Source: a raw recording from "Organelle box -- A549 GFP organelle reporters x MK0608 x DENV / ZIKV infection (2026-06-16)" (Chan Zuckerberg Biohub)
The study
Live human A549 lung adenocarcinoma cells carry one GFP organelle marker and one mCherry virus reporter. Wells are uninfected or infected with dengue or Zika virus, with MK-0608 (an inhibitor of viral genome replication) or its solvent DMSO.

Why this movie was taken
It is one of 9 fields from well A6, uninfected with DMSO, the control for the MK-0608 and Zika wells. Fields of one well may overlap and are not independent replicates. Top left: GFP-G3BP1, a stress granule marker (maximum projection, perhaps not the cells' whole depth). Top right: label-free phase, one plane. Bottom left: mCherry pAL17, a Zika translocation sensor; from general knowledge, such sensors are anchored in the endoplasmic reticulum and move to the nucleus when cut by viral protease. Bottom right: merge, GFP green, mCherry magenta. Spinning-disk confocal, 0.353 µm per pixel. Only 4 frames, at 0, 6, 12 and 18 h after the first, so cells can move, divide or detach unseen. Fixed contrast, gamma 0.7; the brightest parts can saturate. Bleaching, drift and focus are uncorrected. Nobody chose the field for what it shows.

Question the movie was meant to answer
Without virus or drug, how are G3BP1 and the Zika sensor distributed in the cells, and does this, or the cells themselves, change over 18 h?

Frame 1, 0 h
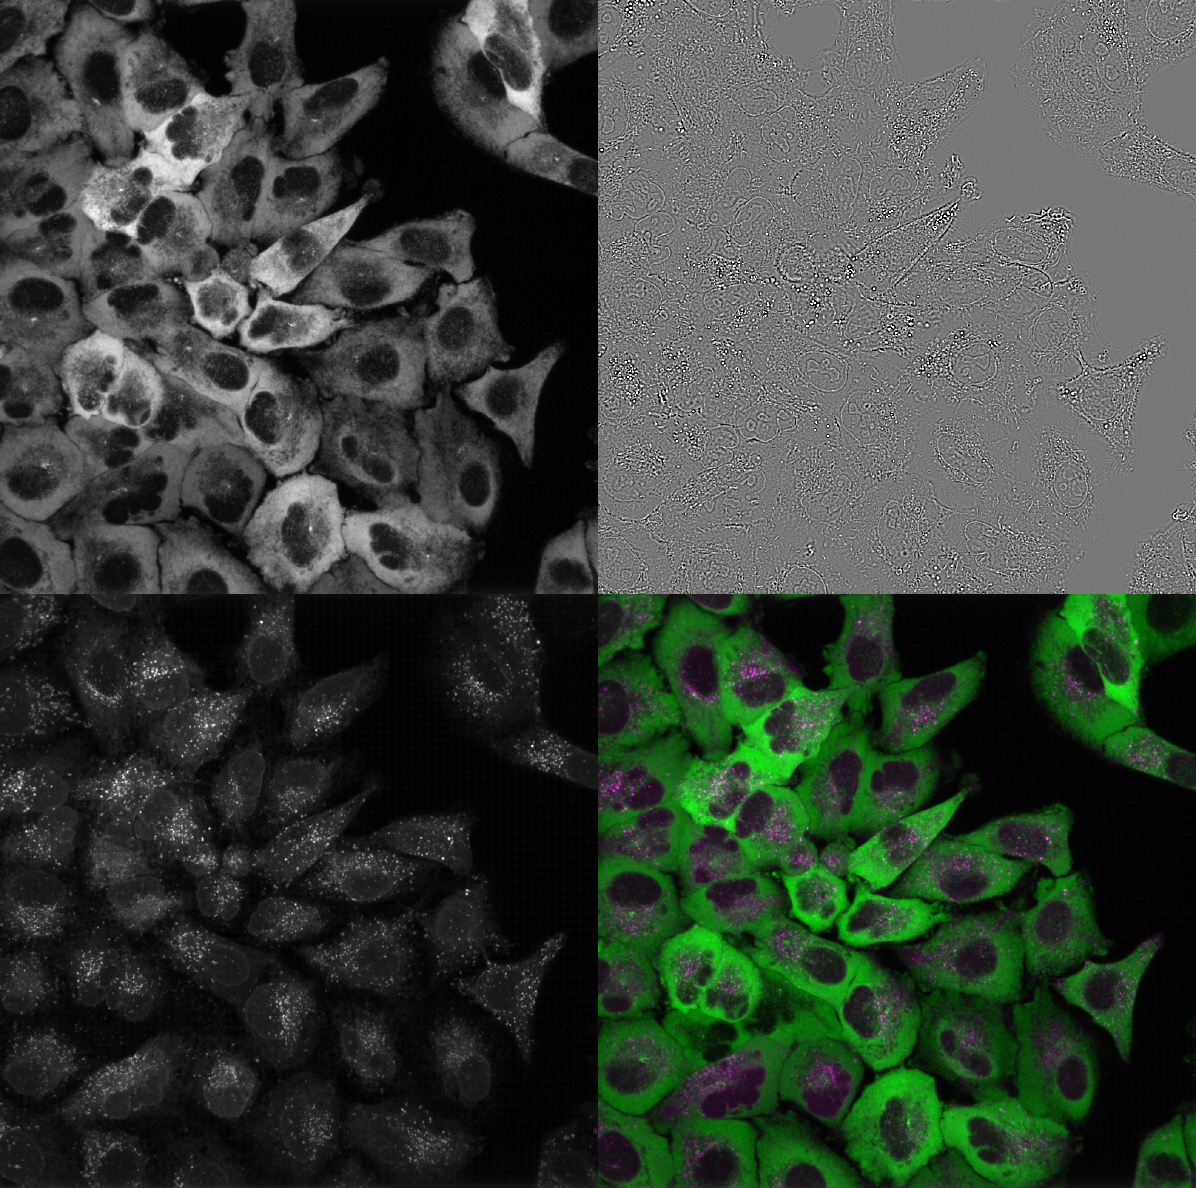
These A549 cells form an epithelial patch with an open margin, and their G3BP1 is in its resting state. G3BP1 is an RNA-binding protein. From other work, when stress stalls translation and ribosome-free mRNA accumulates, it condenses with that RNA into stress granules, and Zika virus can block this under oxidative stress (PMC5531678). Here GFP-G3BP1 fills the cytoplasm smoothly and is largely kept out of nuclei. Many cells hold one or a few small specks, but none shows the cluster of large granules expected of a stress response. Its level differs severalfold between neighbours, probably reflecting unequal expression of the tagged protein.

The Zika sensor should stay on ER membranes unless viral protease frees its mCherry to enter the nucleus. Without virus, nuclei carry only faint signal, about level with the cytoplasm around them, some with a slightly brighter rim that fits nuclear envelope and ER. Most bright signal lies in cytoplasmic puncta, often beside the nucleus; these may be lysosomes, where mCherry stays fluorescent (PMC3931630), or sensor aggregates, but no marker here tells.

Most cells are spread and intact, though roughly two in five already have lobed or multiple nuclei. Two small round bodies about 10 µm across, each with its own sensor puncta, could be newly divided cells not yet respread, dying cells or fragments. The coming 18 h test whether this baseline holds without virus or drug.

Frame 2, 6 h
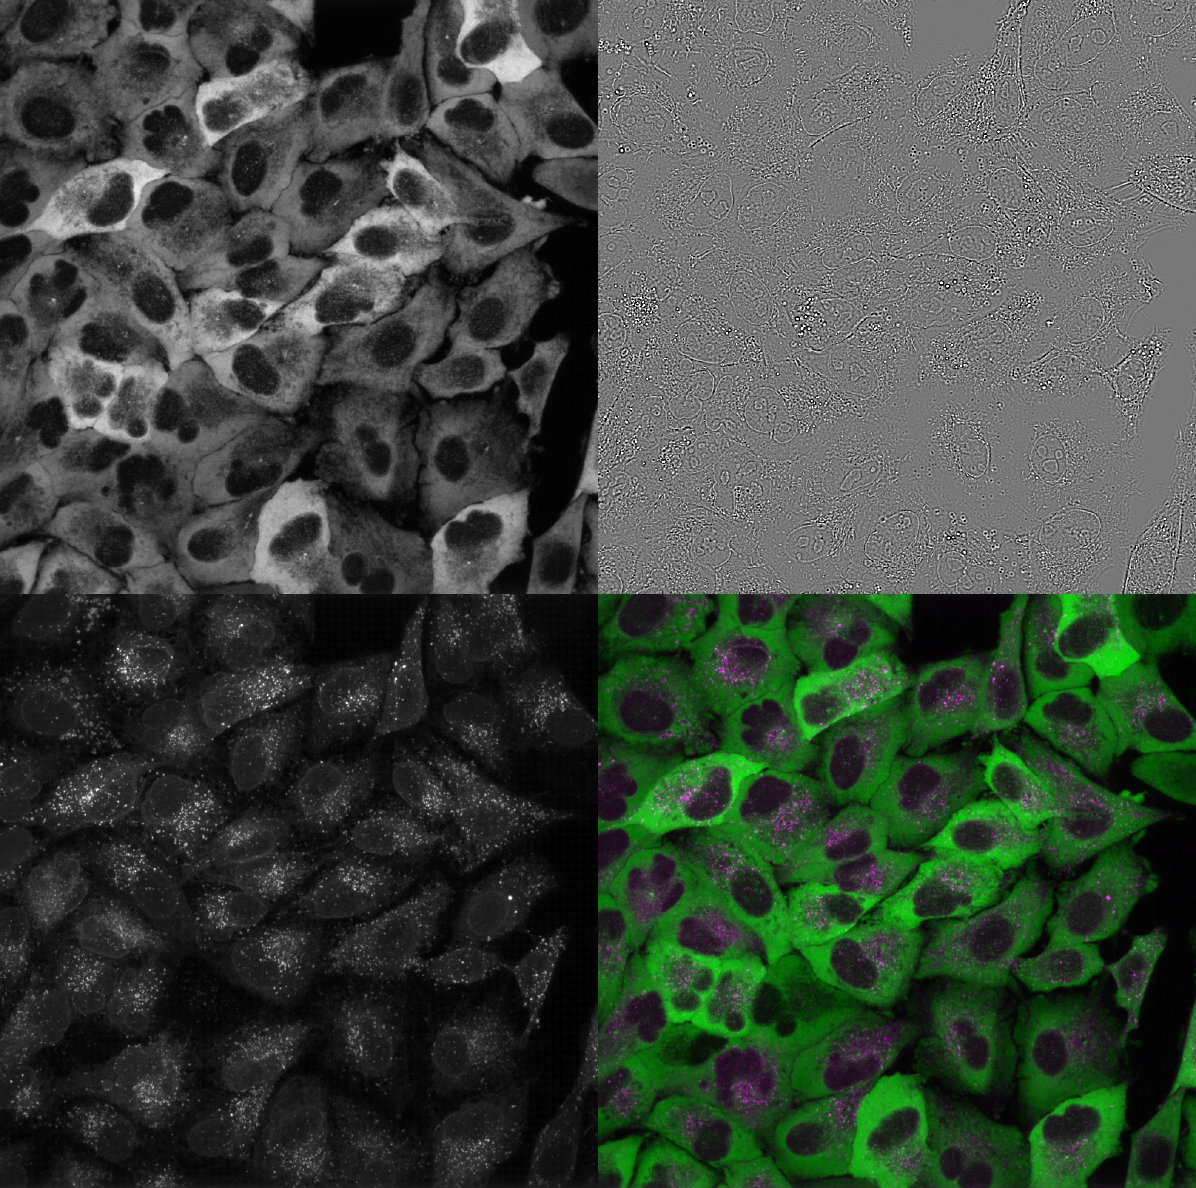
The uninfected cells have closed most of the open space, from about a fifth of the field to about 7%, so migration and spreading continue while both reporters stay at baseline. The patch and the cells across the gap now meet along much of their border, with only narrow spaces left at the top and right. A bright pair on the left stays within about 6 µm of its earlier place, and two bright cells at the lower edge are still near theirs, so whole-field drift does not explain the closure. Free edges probably allowed Rac- and actin-driven protrusion; division or arrivals from outside may also contribute, but six-hour gaps hide the route.

G3BP1 remains smooth in the cytoplasm and excluded from nuclei, with just sparse specks, so this rearrangement is not accompanied by visible stress granules at this time point. The sensor remains in perinuclear puncta, with dim nuclei and faint rims, giving no sign of cleavage. Two adjacent, well-spread cells of similar G3BP1 level now lie close to where the small round bodies were, so respreading, perhaps after a division, is at least as likely as loss. Likewise the two brightest upper-left cells, whose nuclei were lobed or multiple, now appear each to have one smoother nucleus; if they are the same cells, a lobed nucleus need not be lasting damage.

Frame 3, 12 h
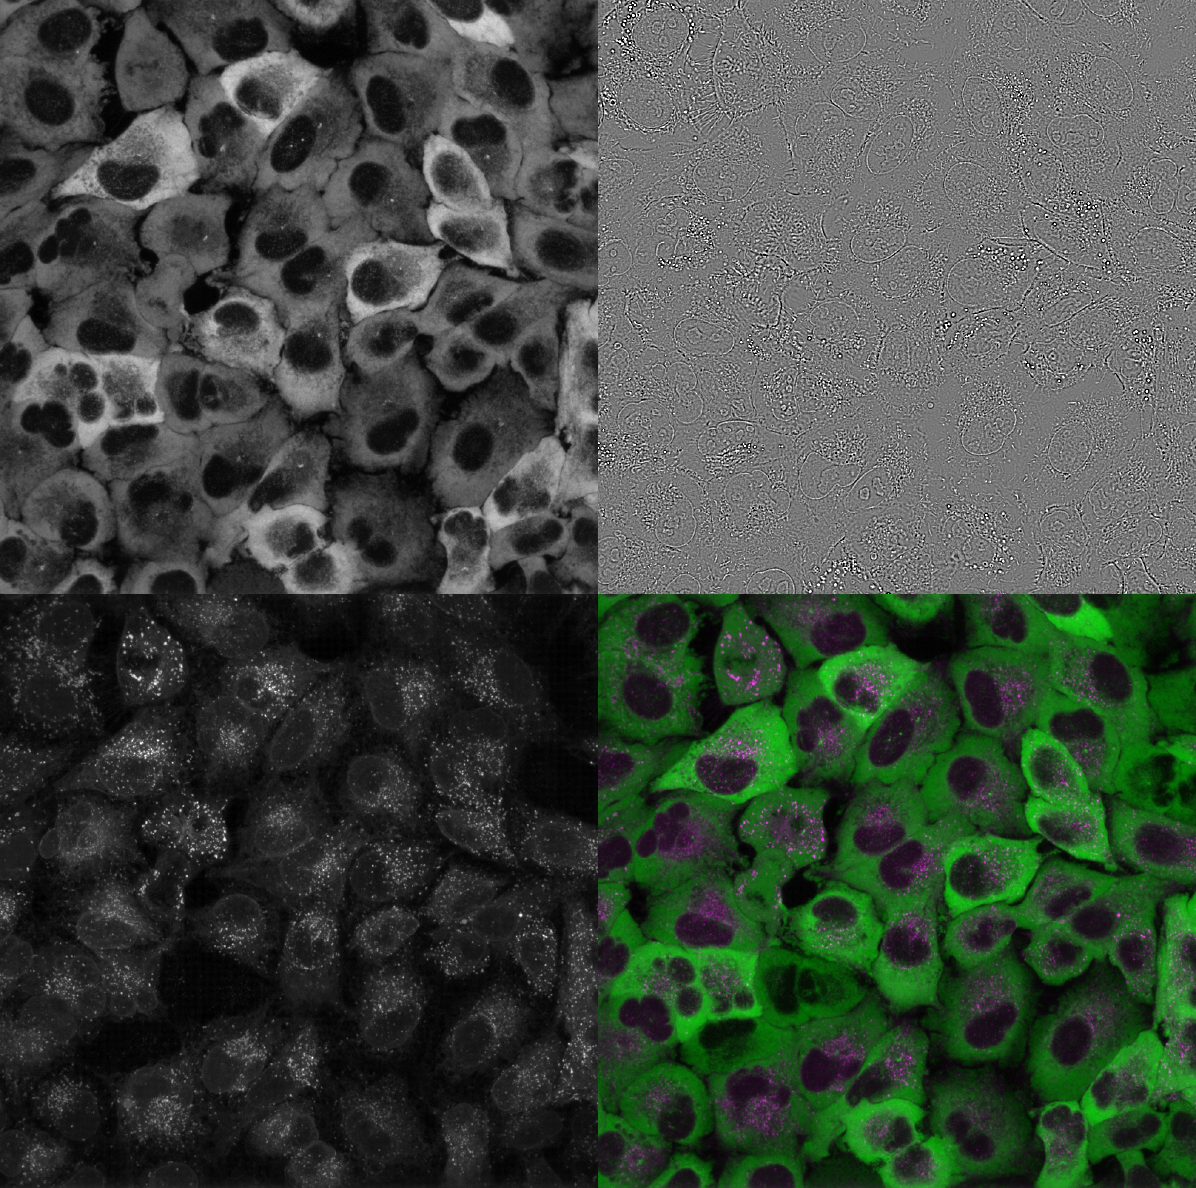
The uninfected cells have nearly filled the open space and are dividing. The right margin is now occupied, partly by a bright elongated cell entering from the edge, and only small gaps remain. Three cells in the upper left no longer show a clear nucleus: G3BP1 spreads through the whole cell around a faint dark centre, and coarse sensor puncta are scattered around it. In two of them the dark zone is a narrow bar, as a metaphase plate would look. This fits mitosis, when the nuclear envelope breaks down and condensed chromosomes exclude cytoplasmic protein. Without a DNA marker, a leaky nucleus in a dying cell remains possible, especially for the lowest one, which has an irregular, two-lobed body.

Other divisions are apparently complete: a bright cell at the lower edge has become two similarly bright neighbours, and beside the bright left-hand pair, a cell carrying almost no sensor has been replaced by two closely apposed nuclei with a fine boundary between them, probably new daughters.

The mitotic-looking cells show G3BP1 losing its nuclear exclusion, not condensing into stress granules. Elsewhere it remains smooth with sparse specks. Sensor still leaves interphase nuclei dim, so there is no sign of protease-like release, but mitotic-looking cells should not be scored for translocation.

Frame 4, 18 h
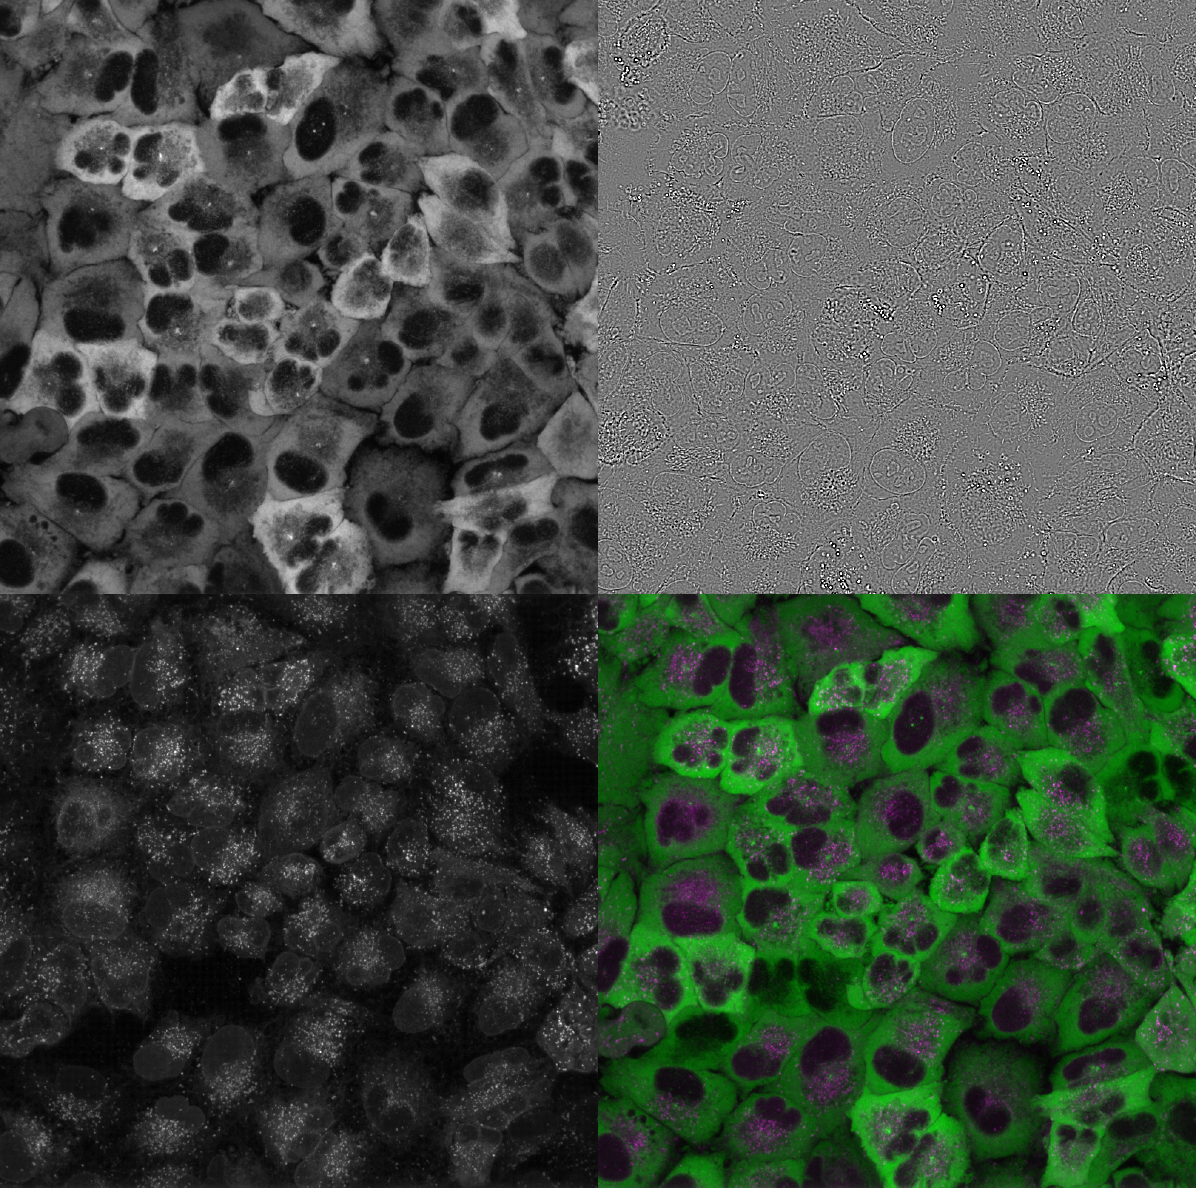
The uninfected cells have divided repeatedly over this interval, packing the sheet more tightly and closing nearly all its gaps; the field now holds roughly half as many cells again as at the start. Unequal GFP-G3BP1 expression acts as a rough lineage tag: at least three bright single cells in the upper left and centre are now replaced by similarly bright pairs. These are probably daughters, though six-hour gaps hide the divisions. Intact side-by-side cells, not remains, now lie where the earlier mitotic-looking cells were, which favours mitosis over death. Mitotic-looking cells are present again: a rounded, two-lobed cell at the left edge with a dark bar, and a bright cell at the right edge with no clear nucleus.

Just over half the cells now have lobed or multiple nuclei, including the new bright pairs and the sensor-poor pair. Early G1 nuclear shape after this burst of division could explain much of it; missegregation, incomplete nuclear reassembly or imaging stress are also possible.

G3BP1 is again excluded from interphase nuclei. Several cells hold one or a few small specks, some near the nucleus, as before, not the granule clusters of a stress response. Sensor stays in perinuclear puncta with dim nuclei, so this baseline holds through proliferation; sensor-poor cells cannot report cleavage.

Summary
These uninfected A549 cells grow from an open-margined patch into a nearly continuous sheet, while G3BP1 and the Zika sensor stay in their resting states. G3BP1 is a soluble cytoplasmic RNA-binding protein that, from other work, condenses into stress granules when translation stalls. The sensor should stay on ER membranes unless viral protease cuts it.

At 0 h, G3BP1 is smooth and kept out of nuclei, and the sensor is mainly in perinuclear puncta. By 6 h, open space falls from about a fifth of the field to about 7%, probably by spreading and migration. At 12 h, three cells lack a clear nuclear boundary: G3BP1 surrounds a faint dark centre, bar-like in two, and coarse sensor puncta lie around it, which fits mitosis. Two other cells have by then been replaced by likely daughters. By 18 h, more bright single cells have been replaced by similarly bright pairs, cells are smaller and more crowded, and new mitotic-looking cells appear. The divisions themselves, and any deaths between frames, are unseen.

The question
The movie answers clearly for distribution in this field, and partly for change. All four frames show diffuse cytoplasmic G3BP1 with sparse specks that do not increase, and sensor puncta with interphase nuclei no brighter overall than the cytoplasm around them. Neither marker switches state. Both reporters can respond: in a Zika-infected field with the same solvent, many nuclei fill with sensor and bright G3BP1 puncta appear by 12 h, neither of which is seen here. The cells do change: they fill space (mostly 0 to 6 h), probably divide (6 to 18 h), and more have lobed or multiple nuclei at 18 h (just over half) than at 0 h (about two in five), by rough count. Mitotic-looking cells lose G3BP1's nuclear exclusion (12 and 18 h), and sensor-poor cells cannot report cleavage. Short-lived granules or translocation between frames would be missed. One control field cannot separate effects of DMSO, imaging and crowding.

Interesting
1. Lobed nuclei may follow division and then smooth out. A bright upper-left cell with one smooth nucleus at 12 h is replaced at 18 h by a pair with lobed nuclei, yet the bright cells there at 0 h had lobed or multiple nuclei and apparently smoother ones by 6 h. This favours an early G1 shape that resolves; missegregation, incomplete nuclear reassembly or phototoxicity remain possible, but many nuclei were lobed from the first frame. Confidence: moderate for lobing after division, low for smoothing, since identity is inferred. Test: a histone marker at 5-minute intervals, with unimaged wells fixed at 18 h.

2. The bright left-hand pair already has lobed nuclei at 0 h and apparently remains a pair, still lobed, through 18 h while other cells divide. It may be arrested, perhaps through p53, or simply cycling slowly. Confidence: low, with one pair and identity inferred. Test: longer tracking with a FUCCI cell-cycle reporter and p21 staining.

3. In every frame, several cells hold one or a few G3BP1 specks, some beside or over the nucleus. They could be small RNA condensates, aggregates of tagged protein or centrosome-associated material; projection hides depth. Confidence: high that they exist, low on identity. Test: z-stacks with poly(A) RNA, PABP, DCP1A and pericentrin, plus cycloheximide, which should dissolve stress granules.

